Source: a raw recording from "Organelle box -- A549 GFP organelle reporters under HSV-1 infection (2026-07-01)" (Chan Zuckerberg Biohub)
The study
Live A549 human lung adenocarcinoma cells, each well carrying one GFP-tagged organelle marker (NPM1, H2BC21, SLC3A2, ACTB, G3BP1 or CLTA), were left uninfected or infected with mCherry-tagged herpes simplex virus 1 (HSV-1) at MOI 3 and imaged on a spinning-disk confocal.

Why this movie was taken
It is one of 16 infected CLTA fields in well B6; 9 uninfected fields in well A6 are the control. The collection follows organelle markers with and without infection; this field was not chosen for what it shows. Top left: GFP-CLTA, a marker for clathrin-coated vesicles, as a maximum projection that may not span the cells' whole depth. Top right: label-free phase, one plane. Bottom left: the virus's mCherry, which reports infection by filling infected cells, one plane. Bottom right: Hoechst (DNA), one plane. Seven frames, at 0, 3, 6, 9, 12, 15 and 18 h after virus was added; 0.351 µm per pixel. Cells can move, divide or detach unseen between frames. Fluorescence is shown with gamma 0.7 and fixed contrast; the brightest parts can saturate. Bleaching, drift and focus are uncorrected. Fields of one well may overlap and are not independent replicates.

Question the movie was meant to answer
Do the clathrin marker, cell shape, nuclei and viral mCherry signal change over 18 h after virus is added, and if so, when and in which cells?

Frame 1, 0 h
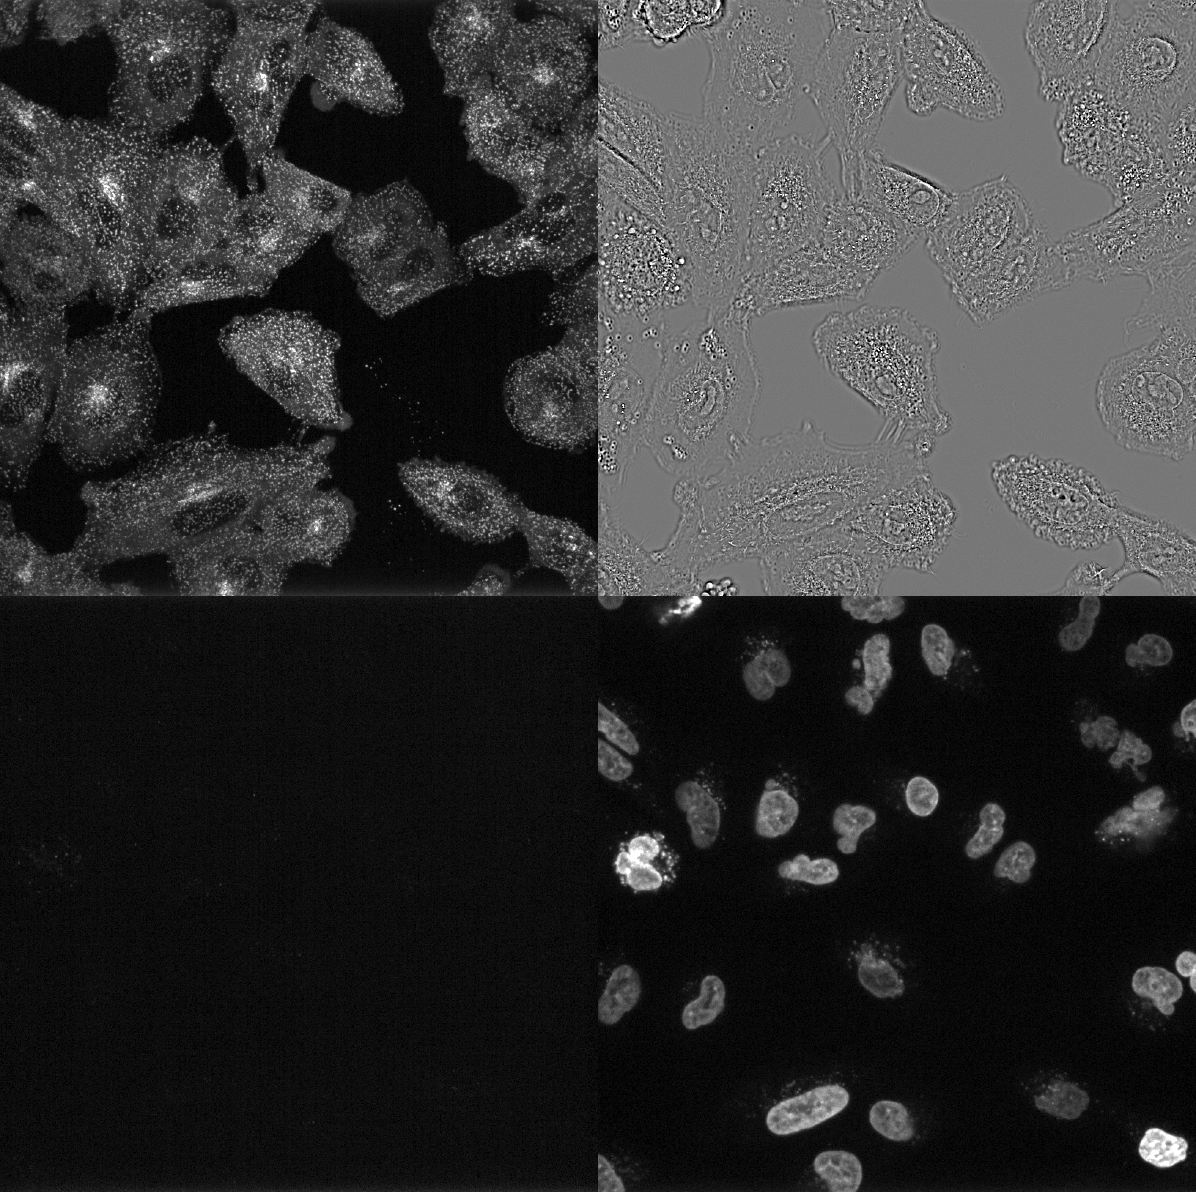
These A549 lung epithelial cells are running ordinary clathrin traffic, with no detectable viral gene expression yet. Clathrin triskelia assemble into coats that bud vesicles from the plasma membrane, carrying receptors inward, and from the trans-Golgi network and endosomes, sorting cargo between compartments. GFP-CLTA, the clathrin light chain, shows both pools: scattered puncta across each cell, probably coated pits and endosomal coats, and a dense cluster beside many nuclei, where the Golgi and recycling endosomes normally sit.

HSV-1 is known to enter by membrane fusion or after endocytosis, send its capsid along microtubules to the nucleus, replicate its DNA there and later wrap new particles in trans-Golgi or endosomal membranes. The experiment therefore asks whether infection remodels the clathrin system, nuclei and cell shape.

At 0 h the mCherry channel is essentially empty, as expected before new viral protein accumulates. Most cells are flat, spread and in contact with neighbours, with oval, indented or lobed nuclei. A few are already abnormal: one granular cell has a bright, multilobed nucleus and very faint mCherry-channel specks, more likely autofluorescence than infection this early. Hoechst specks beside several nuclei are probably dye held in lysosomes. These starting differences must not later be credited to the virus.

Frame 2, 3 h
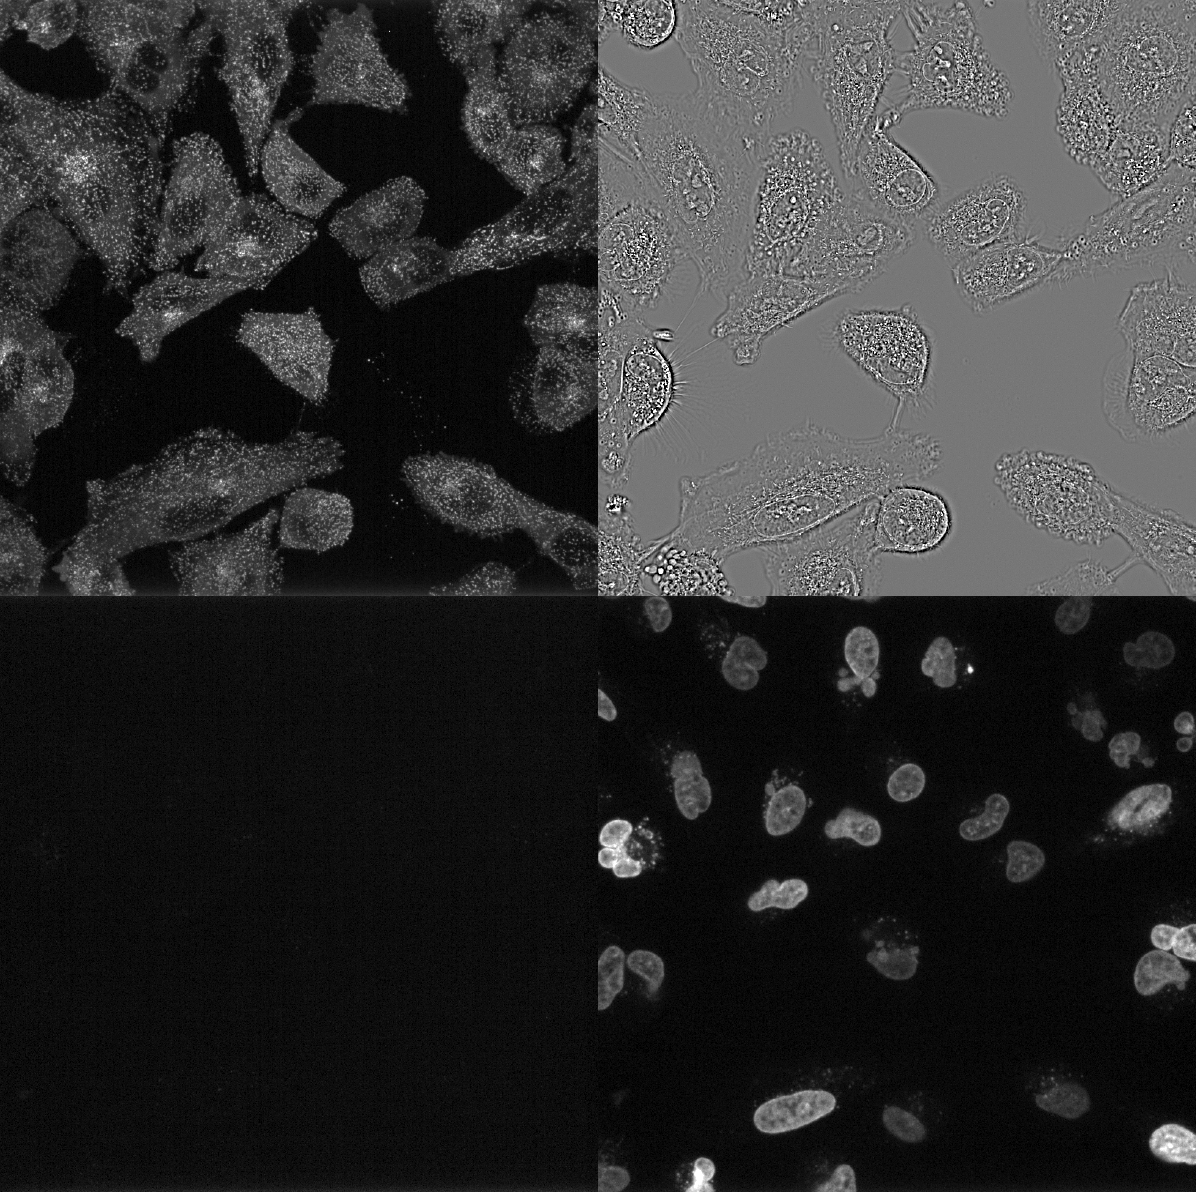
Several cells are pulling in their edges and loosening contacts, before any viral mCherry is detectable. The isolated central cell has shrunk to a compact body with a thin trailing tether. A left-edge cell has drawn back, leaving many fine retraction fibres, and a lower cell has rounded beside its still-spread neighbour. The rounded cell's nucleus is oval with no condensed chromosomes, which argues against mitotic rounding. Actomyosin contraction and loss of adhesion probably drive this. Cells now cover 58% of this field, down from 64%, whereas three uninfected fields gained 4 to 8 points over the same hours. Two other infected fields had not yet shrunk, however, so early HSV-1 products are a possible cause and local motility or handling stress is not excluded.

GFP-CLTA puncta persist, but the cluster beside the nucleus is dimmer or less distinct in many cells. Clathrin may be leaving Golgi or endosomal membranes. Mean CLTA signal over the cells falls only about 9%, so bleaching alone explains little, although cell thickness and focus may contribute; the large upper-left cell keeps a clear cluster.

Nuclei shift and change outline without a shared chromatin change. An empty mCherry channel does not exclude entry or early viral transcription. The multilobed cell's specks have faded, supporting autofluorescence.

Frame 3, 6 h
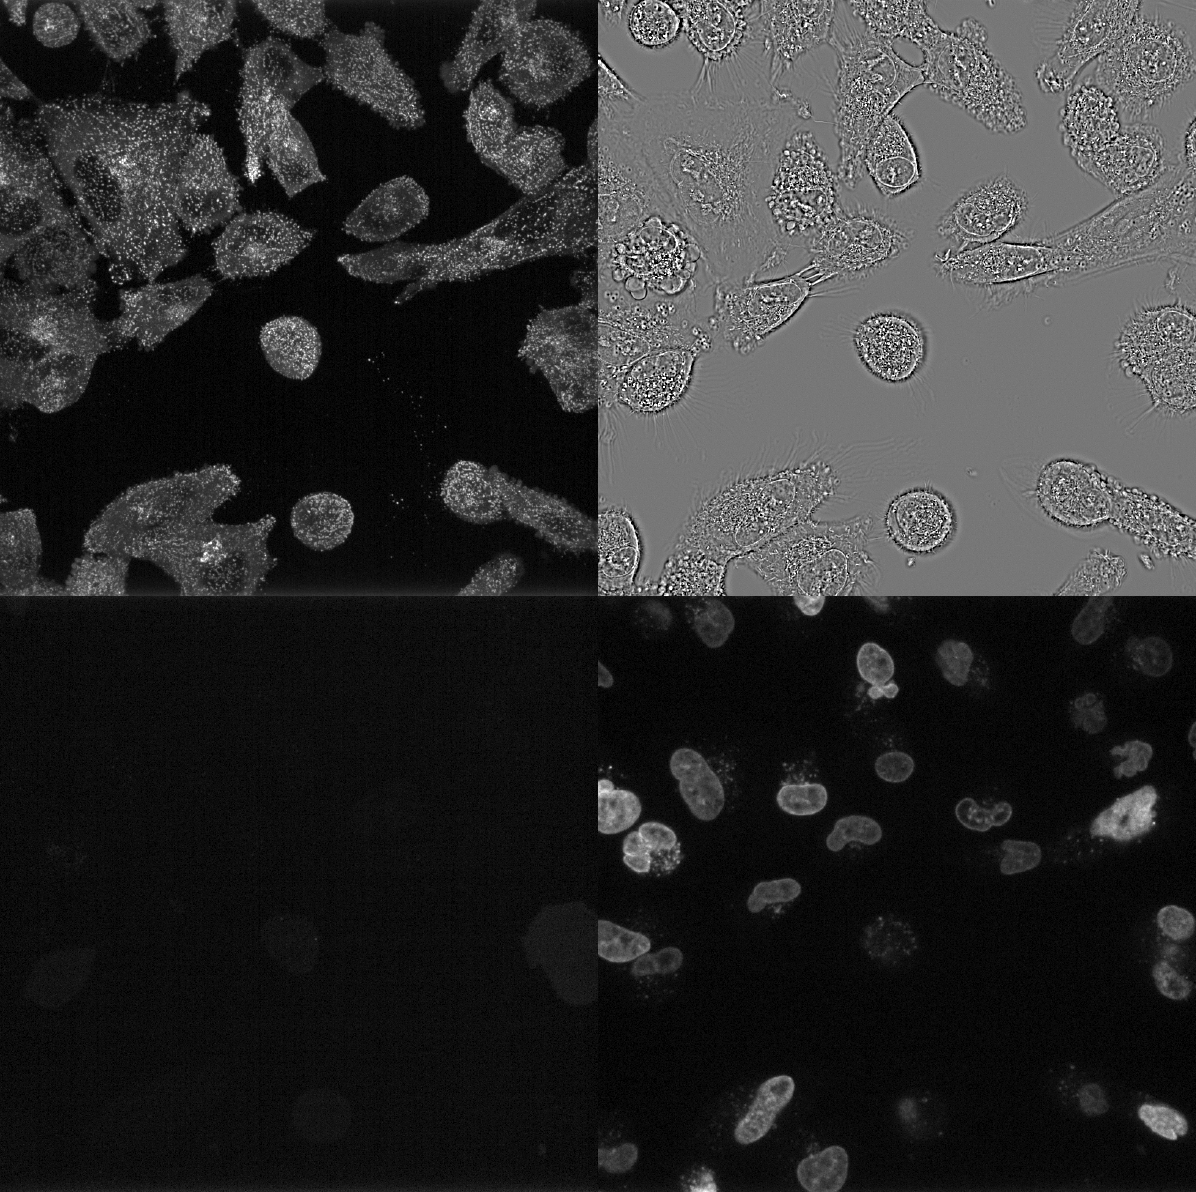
Viral gene expression has now crossed the detection limit in a few cells, and they are ones already pulling in. Faint mCherry fills the isolated central cell and the lower rounded cell, now both nearly spherical, plus the left-edge cell that had retracted by 3 h and a retracting right-edge cell, the brightest. Two more cells are only just above background: the upper cell of a central pair and the long lower cell, which has shortened and left fibres. Early HSV-1 products probably disturbed adhesion or actomyosin before enough mCherry accumulated to see, though thicker round cells also give more single-plane signal. Cell cover has dropped in this and two other infected fields while three uninfected fields keep spreading, which strengthens the viral explanation.

Retraction also reaches mCherry-negative cells, such as a newly rounded lower-right cell; these may lag in expression or be uninfected. The multilobed cell now blebs and still shows only autofluorescent specks; cortical contraction, early infection or injury could each cause this.

Rounded cells carry dense CLTA puncta without a distinct perinuclear cluster, partly because projection stacks their surface. A spread lower cell has a brighter, coarser cluster, so the earlier dimming is not a uniform loss of clathrin from Golgi or endosomes.

The upper paired cell's nucleus has a bright DNA rim and clumps around a darker interior, just as its mCherry becomes barely detectable; replication compartments pushing chromatin outward would explain it. The round cells' dim nuclei probably left focus.

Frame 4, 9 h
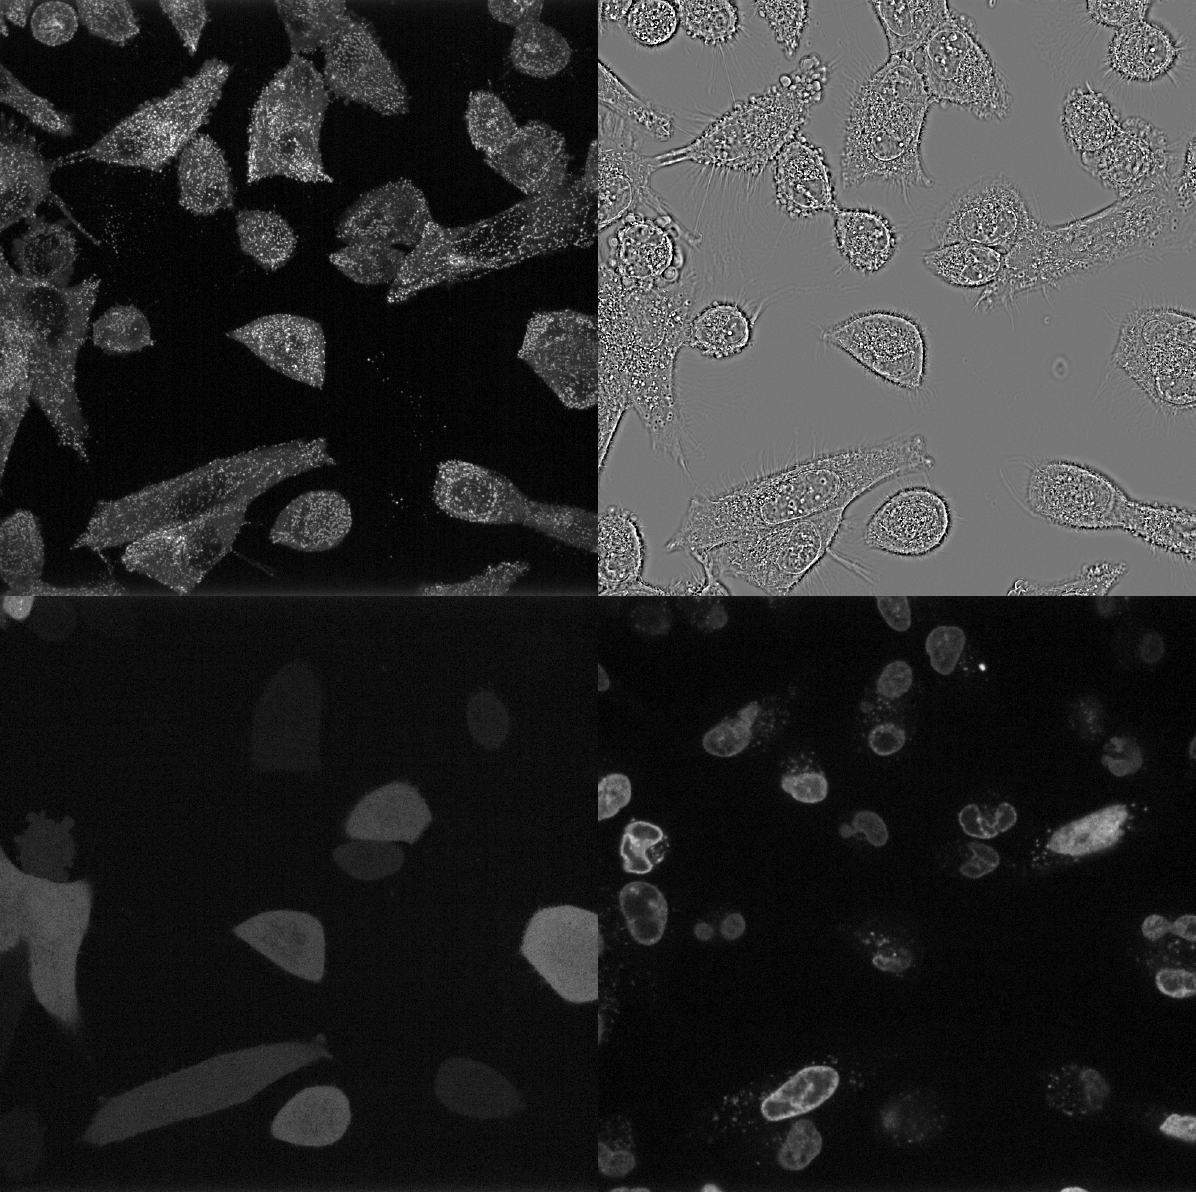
Viral gene expression has spread through much of the field, and in some infected cells the nucleus is probably being taken over. mCherry has brightened about tenfold or more in the four cells clearly positive at 6 h, has climbed from the detection limit in the upper paired cell and the long lower cell, and newly fills the lower paired cell, the blebbing cell and several others, faintly in some. Such staggered onset fits differences in virus dose or timing of entry; in other HSV-1 time-lapse work onset also varies by more than 3 h between cells (PMC5671993).

The upper paired cell's nucleus keeps its bright DNA rim and darker interior. The long lower cell and the blebbing cell now show the same pattern, fitting HSV-1 replication compartments pushing host chromatin outward. The blebbing cell is therefore infected, although its nucleus and granularity were unusual from the start.

Rounding is partly reversible: the central and lower round cells have regained pointed edges while making more mCherry. Others still lacking mCherry have rounded, so shape alone does not identify infection.

CLTA puncta persist, but the left-edge and long infected cells lack a clear perinuclear cluster, suggesting Golgi or endosomal clathrin has dispersed. The mCherry-negative long cell beside the pair keeps one.

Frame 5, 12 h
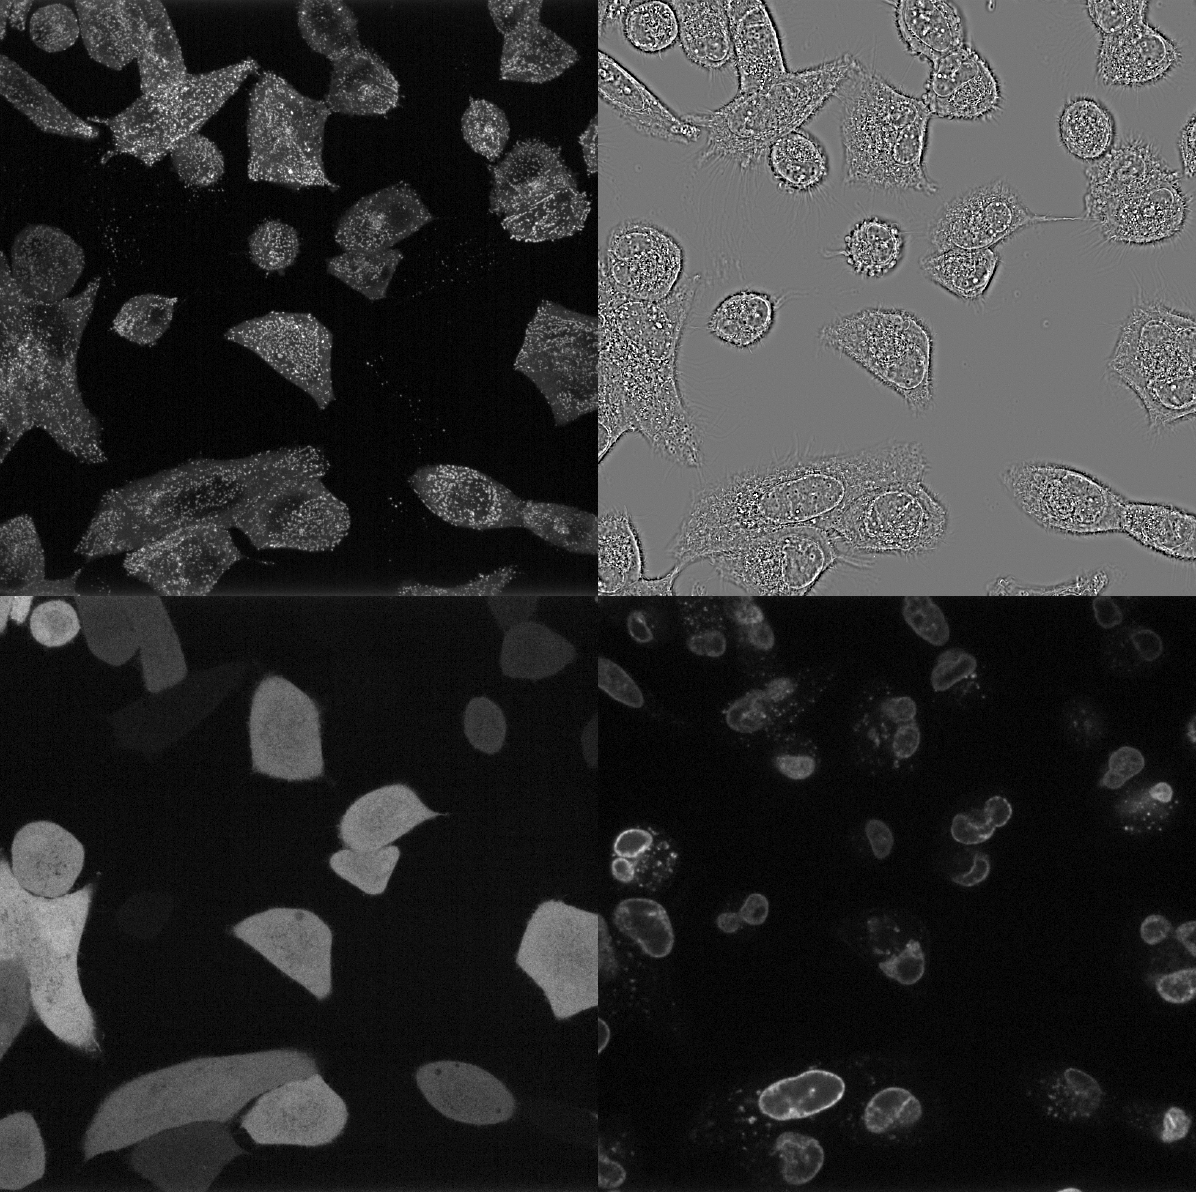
The infected cells are now in strong viral protein production, and late starters are joining them. mCherry brightens in nearly every cell already positive. The upper central cell goes from barely detectable to bright in 3 h, about twelvefold, while a small right-hand cell rises about threefold, so expression rate varies as well as onset. Several upper-left cells, the cell below the long lower one and a top-right cell are newly positive.

High viral expression does not keep cells rounded: the lower cell, round since 3 h, has respread against its neighbour. The blebbing cell has become smooth and intact while its mCherry rises about sevenfold, so its blebbing was not terminal apoptosis. The mCherry-negative long cell has probably withdrawn toward its upper-right neighbour, leaving CLTA puncta behind.

Bright DNA rims persist in the long lower cell and now appear in the respread cell, whose chromatin also forms an internal band, consistent with expanding viral replication compartments. CLTA puncta persist, and two infected cells retain them around the nucleus, so clathrin dispersal is not a uniform result of infection.

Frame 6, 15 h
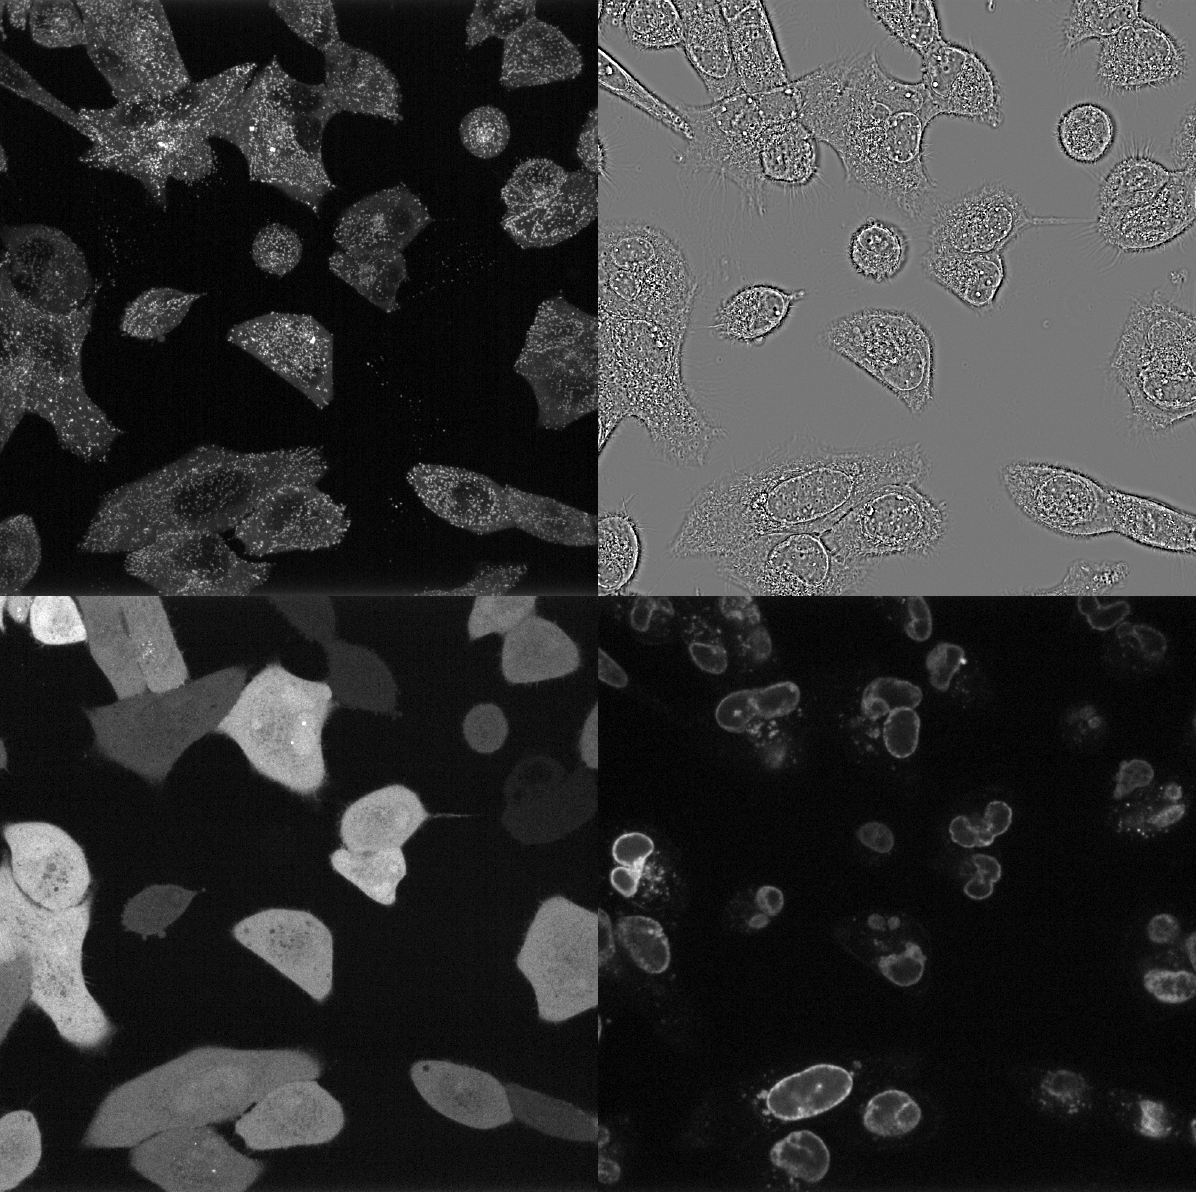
Most cells in view are now making viral protein, and the late starters are catching up. The spread upper-left cell and the small pointed left-central cell rise from barely detectable to clear mCherry. The lower-right cell and the top-centre pair become plainly positive, and a right-hand cell appears for the first time. The isolated round cell is only just above background. A compact cell pressed against the upper-left cell has been compact since 6 h and is still mCherry-negative, so retraction still does not identify viral expression.

Nuclear reorganisation follows the same stagger: the upper central and upper-left cells now have sharper DNA rims, consistent with growing replication compartments, though focus contributes. Two bright mCherry foci over the upper central nucleus may be protein accumulations.

CLTA becomes coarser in some cells rather than simply dispersing: the upper central and wedge-shaped central cells gain bright foci, possibly clustered endosomal or Golgi coats. The upper-left cell also seems to concentrate CLTA near its nucleus, but its compact neighbour overlaps it there in the projection. Enlarging mCherry-excluding spots in the wedge-shaped and formerly blebbing cells suggest vacuoles. The latter has flattened against its neighbour, and a visible boundary argues against fusion. No infected cell has visibly lysed.

